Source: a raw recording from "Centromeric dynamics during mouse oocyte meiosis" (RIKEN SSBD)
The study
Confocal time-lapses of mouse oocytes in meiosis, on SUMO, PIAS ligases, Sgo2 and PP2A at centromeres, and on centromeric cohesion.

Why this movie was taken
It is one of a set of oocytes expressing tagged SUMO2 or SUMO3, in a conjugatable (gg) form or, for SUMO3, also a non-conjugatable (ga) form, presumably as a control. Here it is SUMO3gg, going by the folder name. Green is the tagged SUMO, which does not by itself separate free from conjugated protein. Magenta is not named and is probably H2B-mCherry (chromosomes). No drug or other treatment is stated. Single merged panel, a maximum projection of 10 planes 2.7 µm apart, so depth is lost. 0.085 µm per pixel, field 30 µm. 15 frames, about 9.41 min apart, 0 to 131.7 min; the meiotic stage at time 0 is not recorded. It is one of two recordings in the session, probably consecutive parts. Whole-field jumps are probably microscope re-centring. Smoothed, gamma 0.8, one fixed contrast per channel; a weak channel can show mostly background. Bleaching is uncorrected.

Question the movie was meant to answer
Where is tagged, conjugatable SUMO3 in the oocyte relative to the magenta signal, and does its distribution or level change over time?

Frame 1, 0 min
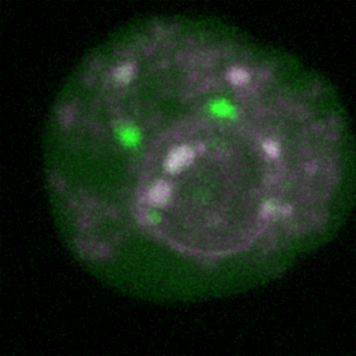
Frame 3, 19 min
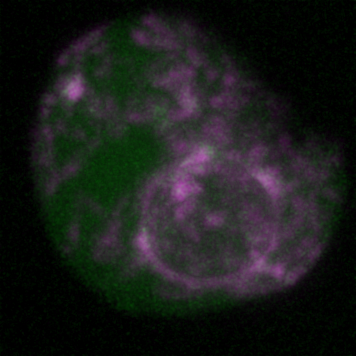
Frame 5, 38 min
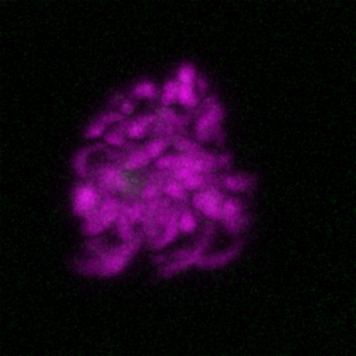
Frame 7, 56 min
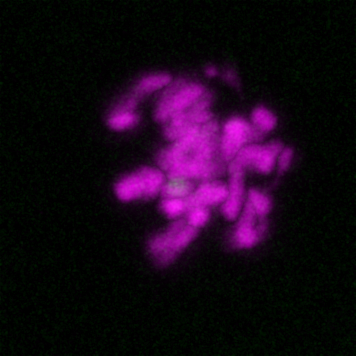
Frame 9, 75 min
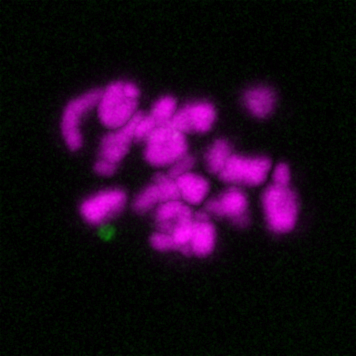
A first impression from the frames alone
Nucleoplasmic SUMO3 bodies dissolve while the nucleus still retains SUMO3. Seen: both bright bodies are compact at 9 min and gone, or only a faint haze, at 19 min. Diffuse SUMO3 is still confined to the nucleus then and is lost only by 28 min. Established: CDK1 and related kinases can dissolve phase-separated nuclear bodies at mitotic entry, and mouse oocytes lack PML bodies. Inference: dissolution precedes dilution, so it may be an early, envelope-independent readout of CDK1 or SUMO-protease activation. A timed step of this kind could release SUMO or its targets just before breakdown. The diffuse pool does not visibly brighten, so the released SUMO3 is either small in total or degraded, masked or spread evenly.

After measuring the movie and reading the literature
SUMO bodies vanish just before oocyte nucleus opens
In three of four mouse oocytes, bright nuclear bodies of tagged SUMO nearly disappeared by the last image before the nucleus opened, but in only two of the four was the rest of the nuclear SUMO clearly still in place at that moment.

What is missing comes first: there is no permeability reporter, arrested oocyte, inhibitor, z-plane or fast sampling here, so whether body loss is independent of the nuclear envelope, and what causes it, is untested.

Before a mouse oocyte divides, its large nucleus holds tagged SUMO3 as a diffuse pool, on dense chromatin and in a few bright bodies. The first reader saw two such bodies vanish between 9 and 19 min in a nucleus still closed and still holding SUMO3.

The disappearance is real. The saturated bodies gained slightly, then fell by more than 90% in one interval. Nuclear area and total chromatin signal hardly changed. Projection of ten planes could hide a body leaving the stack, and chromatin did shift, but two bodies leaving together is unlikely.

The second half fails here. In the same interval quadrant medians of SUMO3 fell 26-29%, and total nuclear SUMO3 fell 35% with chromatin signal flat. The nucleus may already have been leaking or degrading SUMO3. Cytoplasm is clipped to black before and after breakdown, so it cannot decide.

Sister oocytes give better evidence. In SUMO3gg_2_L16, bodies present for about 28 min nearly vanish in the last closed frame, with the total slightly up. In SUMO2gg_2_L20 a nucleolus-sized body, fluctuating but large, disappears in the last closed frame, again with the total up. One frame later most of each pool is gone. SUMO3gg_2_L17 is the exception: a body, dimmer, remains in its last closed frame. So body loss was seen in 3 of 4 conjugatable oocytes, and with the pool clearly retained in 2 of 4; for SUMO3 alone, 1 of 3. One non-conjugatable oocyte, near the display ceiling, showed no bodies.

Return of SUMO to the nucleoplasm is suggested only in L20, whose DNA-poor region rose 41%; L16 rose 13%, no more than the body-free control's 16%, and L17 rose 20% while keeping a body. Shrinkage of the nucleus explains much of this. L16's chromatin-bound SUMO barely changed, so removal is not uniform.

CDK1, DYRK-type kinases or SUMO proteases as cause are inference. An early barrier defect remains the chief rival, with precedent in chicken cells, and could act without lowering the total.

The source paper was not found. The nearest paper opened, PMC9194678, shows SUMO foci without PML bodies in fixed oocytes; only the live timing is left as new, in 2 of 4 cells. Fast 3D imaging with a permeability reporter, milrinone arrest and CDK1 inhibition would decide.

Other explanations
1. Early partial barrier loss, diluting SUMO or admitting cytoplasmic factors. About 35% overall, about even in the main movie: for, 22-35% green loss with constant red there, and barrier loss before visible breakdown in chicken cells (PMC8823707). Against, totals do not fall in L16 and L20; but entry of small amounts of cytoplasmic factors would not lower the total, so this is not excluded there either.
2. Bodies outside the stack. Under 10%: for, the nucleus (about 25 µm) nearly fills the 27 µm stack, planes are 2.7 µm apart, chromatin shifted, and one nearby chromatin spot lost its compact form at 19 min. Against, two bodies vanish together, area and red total hold, and it repeats.
3. Bleaching or spontaneous turnover. Under 5% for bleaching; spontaneous turnover timed to breakdown by chance is unlikely in three oocytes but untested without arrested controls.
4. Degradation or fluorophore loss in the main movie: not excluded, under 15%.
5. Overexpression or stress assemblies (for example SUMO in SC35 compartments): possible for what the bodies are (about 30%), compatible with the timing.
Rivals 1-4 concern timing and overlap in part; 5 concerns identity.

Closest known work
Nearest: PMC9194678 (opened): fixed mouse oocytes; SUMO nucleoplasmic, at pericentromeric heterochromatin and, in maturing oocytes, in nucleolar dots; no endogenous PML bodies; SUMO joins enlarged SC35 compartments on proteasome inhibition or heat shock. Same: SUMO foci without PML bodies. Differs: the passages read do not time body loss against breakdown. What is left as new is only that timing, in live cells, in 2 of 4 oocytes.
PMC4616058 (opened, passages): SENP3 near the nucleolus, needed for GVBD; knockdown lowered SUMO-2/3 conjugates. A candidate regulator; no live body dynamics in the passages read.
PMC8823707 (opened, passages): chicken DT40; ribonucleoproteins leave chromatin in earliest prophase and the barrier is lost before visible breakdown. Same order problem, different cell, not SUMO bodies.
PMC11982682 (opened, passages): SC35 speckles larger and fewer in SN mouse oocytes; no SUMO or breakdown timing in the passages read.
PMC6721746 (opened, passages): review of PML bodies in mitosis and SUMO-SIM chemistry; analogy only.
PMC8082495 (opened, passages): FBL-GFP nucleolar patterns in GV oocytes; no timed disassembly in the passages read.

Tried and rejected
Cytoplasmic rise as a leak test: clipped at the black floor even after full release, so uninformative. Conservation of SUMO by integration: unsafe with saturation and maximum projection (a body over nucleoplasm hides it, and spreading it raises the projected sum), so totals are used only for direction; they rose 4-13% in L16, L20 and also 14% in L17, where a body persisted, so the rise does not by itself track body loss. The ga control is near the ceiling (median 136-153 of 255, 63-180 saturated pixels): off-chromatin bodies could show only up to about 1.8 times the median, enough to pass the 0.5 threshold but a compressed test, n = 1. Body lists after breakdown are unusable, as the median collapses. Body identity was untestable (no marker). The last search was refused, so live SUMO imaging at mitotic entry was not searched.

